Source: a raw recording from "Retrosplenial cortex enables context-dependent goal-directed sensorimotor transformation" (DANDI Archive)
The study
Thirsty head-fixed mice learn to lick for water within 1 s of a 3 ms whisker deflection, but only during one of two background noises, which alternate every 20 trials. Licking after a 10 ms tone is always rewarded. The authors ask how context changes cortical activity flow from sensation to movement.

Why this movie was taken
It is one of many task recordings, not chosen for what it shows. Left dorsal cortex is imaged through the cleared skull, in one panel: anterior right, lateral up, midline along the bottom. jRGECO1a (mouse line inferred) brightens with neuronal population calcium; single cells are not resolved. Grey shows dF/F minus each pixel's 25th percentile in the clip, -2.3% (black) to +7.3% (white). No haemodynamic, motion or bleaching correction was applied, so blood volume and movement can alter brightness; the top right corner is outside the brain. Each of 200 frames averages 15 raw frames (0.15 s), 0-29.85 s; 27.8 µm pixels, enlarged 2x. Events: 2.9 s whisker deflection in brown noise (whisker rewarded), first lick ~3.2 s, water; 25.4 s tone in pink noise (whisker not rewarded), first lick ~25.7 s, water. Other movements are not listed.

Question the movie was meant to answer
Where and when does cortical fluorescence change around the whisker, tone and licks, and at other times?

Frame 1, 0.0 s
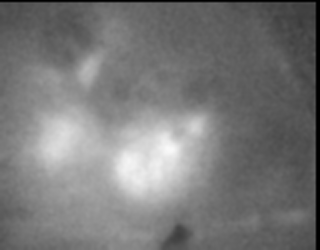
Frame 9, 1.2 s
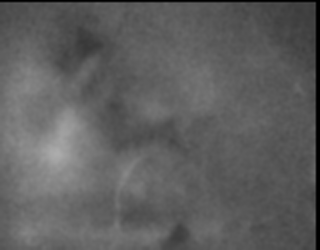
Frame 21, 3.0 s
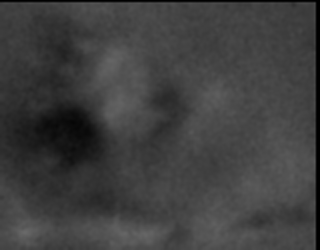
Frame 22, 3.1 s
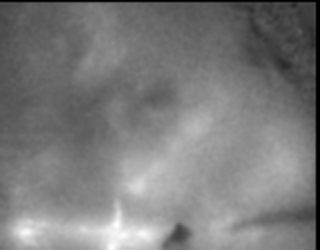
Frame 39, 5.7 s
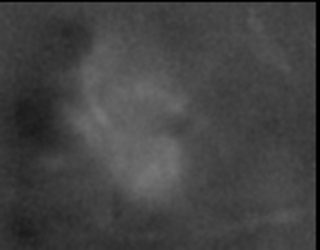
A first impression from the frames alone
A four-step sequence seen twice: limb burst, visual activity, compact forelimb low, visual silence. Seen: limb/trunk cortex bursts at 0.0 s and 6.2-7.4 s. After each burst, posterior, probably visual, cortex leads (1.7 and 8.3-8.4 s). A small deep low then opens at nearly the same presumed forelimb site (1.5-1.7 and 8.6 s), and visual cortex drops steeply (3.0 and 9.0 s). The lag from forelimb low to visual collapse differs (about 1.3 versus 0.4 s), so order is conserved better than timing. Inference: cortex may follow a preferred route out of a movement-related burst, with the forelimb site an early node of the silence. This also suggests that the visual drop at 3.0 s belongs to an internal sequence rather than being whisker suppression. The notes describe the parts but not the repeated motif. Two repeats can arise by chance, and the first burst began before the clip.

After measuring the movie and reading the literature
Two look-alike brain sequences, probably a coincidence
Twice in one half-minute recording, a burst in a mouse's presumed limb cortex was followed by bright visual cortex, a small dark spot in presumed forelimb cortex and then dark visual cortex, but in four other recordings this order followed bursts no more often than chance, so it is probably ordinary shifting activity rather than a fixed route.

The tests this claim most needs, alignment to body video and correction for blood volume, cannot be run here. The test that could be run, repetition beyond chance, came out against it: the order follows 2 of 4 limb bursts in this clip but 2 of 16 in four other calcium movies, 1.4 expected from time-shifted traces (p 0.42).

The pieces are real. Presumed limb cortex is bright at 0 s and reaches the display ceiling between 6.3 and 7.2 s. Compact lows in presumed forelimb cortex stand out at 1.5 and 8.55 s, about 0.13 mm apart. Visual cortex falls to -1.6% at 3.0 s and to the display floor at 9.0 s.

The repeat is looser than described. Visual cortex is already bright as the clip opens and mostly fades; the second time it rises. The first forelimb low lasts about 0.6 s, the second a single frame. The delay to visual collapse is 1.5 s, then 0.45 s. The other two bursts lead to no such lows. At 15.15 s visual falls first, without a preceding burst.

The compact lows are probably neuronal, though this is inference from one calcium-insensitive mouse, whose swings are slow and hemisphere-wide and whose local contrast changes several-fold more slowly. Averaging and baseline subtraction cannot explain lags longer than 0.3 s, but excerpting matters: the first burst began before the clip.

Some measurements favour an order. In this clip only 3 of 92 other sites do as well as the forelimb site. A mild threshold puts forelimb lows before visual lows (20 of 46, p 0.006), and mild forelimb lows follow all 19 bursts. One of four motif thresholds reaches p 0.047. None is corrected for multiple tests. The clip result comes from the place where the motif was chosen; the others vanish, or reverse, at different thresholds. In the other movies all 92 sites match the forelimb site. With about twenty bursts a weak or mouse-specific tendency remains possible.

The claim about the whisker is also unsupported. Visual lows occur without whisker stimuli, so the 3.0 s drop need not be whisker-driven; but it begins within a frame of the stimulus, and one event cannot decide.

The source passages read analyse stimulus-aligned averages and zero-lag correlations, not such sequences. The nearest paper opened, PMC10592480, reports limb activation in locomotion and random-phase fluctuations at rest; PMC5401891 describes conserved slow-wave routes. What is left as new is a resemblance between two runs, best taken as chance.

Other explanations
1) A preferred route out of a burst, forelimb cortex an early node. For: 2 of 4 bursts in the clip, lows ~0.13 mm apart, 3 of 92 sites do as well there. Against: 2 of 16 elsewhere at chance; order flips with threshold. About 8%.

2) Specific visual suppression after a burst, without the forelimb step. For: z < -2 follows 8 of 15 bursts in other movies, null 5.3, p 0.07. Against: 9 of 15 at z -1.5, null 7.3, p 0.25; 12 of 15 at z -1, null 12.2. About 9%.

3) Haemodynamics, movement or processing. For: no correction; tdTomato shows slow hemisphere-wide swings to about -2% (7 and 26-27 s). Against, for compact lows: they open within 0.15 s; tdTomato local contrast never falls faster than 0.18% (forelimb) or 0.37% (visual) a frame, against 1.0-2.1% and 1.6-2.4% in calcium movies. One control mouse only. About 8% as main cause.
Averaging, baseline and excerpt: 15-frame averaging hides order below 0.15 s, but the main lags are longer and survive 0.3 s bins. The percentile baseline only shifts each pixel's zero. The display clips limb peaks and the 9.0 s low. Excerpting matters most: the first burst began before 0 s, so its onset and true order are unknown, and a 30 s clip has only four bursts.

4) Whisker-evoked suppression at 3.0 s: visual falls +0.8 to -1.6% in the frame just after the 2.9 s stimulus as whisker S1 rises -0.3 to +1.2%. Visual lows at 9.0, 15.15, 19.2 and 26.7 s have no whisker stimulus, so none is required; one event cannot exclude it.

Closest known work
Nearest: PMC10592480 (opened, passages read; Shahsavarani 2023). Same: awake jRGECO1a mice; forepaw and hindpaw cortex rise in locomotion, visual cortex is transiently active at locomotion onset, and quiet rest shows strong fluctuations of random phase linked to arousal. Differs: haemodynamic correction, 10 s correlation windows, no limb/visual/forelimb-low order in the passages read. Left as new: only the described two-run resemblance, which does not replicate above chance.

PMC5401891 (opened, passages read; Shimaoka 2017). Same: conserved slow-wave routes, including somatosensory to visual. Differs: voltage indicator, depolarising global waves, anaesthesia toward waking.

PMC10120783 (opened, passages read). Same: wide-field calcium after stopping. Differs: GCaMP6f averages; decreases after motorised stopping, particularly in lateral M1 and medial M2.

PMC9722264, PMC5444901 (abstracts only): active and silent periods, and up/down transitions in quiet wakefulness.

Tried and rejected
Could not be run: body-video alignment, haemodynamic correction, whole-session burst averages; so movement and cause are untested. Came out against the motif: circular-shift nulls in other movies (ROI and contrast measures, burst thresholds +1.5 to +3%, z -1 to -2), site control in other movies, low-onset order at z -2, and the compact-low-triggered visual average (22 onsets, no clear later collapse, mean z about -0.5 to 0). Came out against my reading, each threshold-dependent or confined to the discovery clip: forelimb-first at z -1 (p 0.006), mild forelimb lows after 19 of 19 bursts (at z -1.5: 9, null 8.7; at z -2: 4, null 4.2), motif p 0.047 at one of four contrast thresholds, site control in the clip (3 of 92). Reversed motif order was at or below forward order in most settings. Sensitivity: the ROI motif test finds both described runs at the main settings, though only one of them at burst +1.5%. No repeated frames.

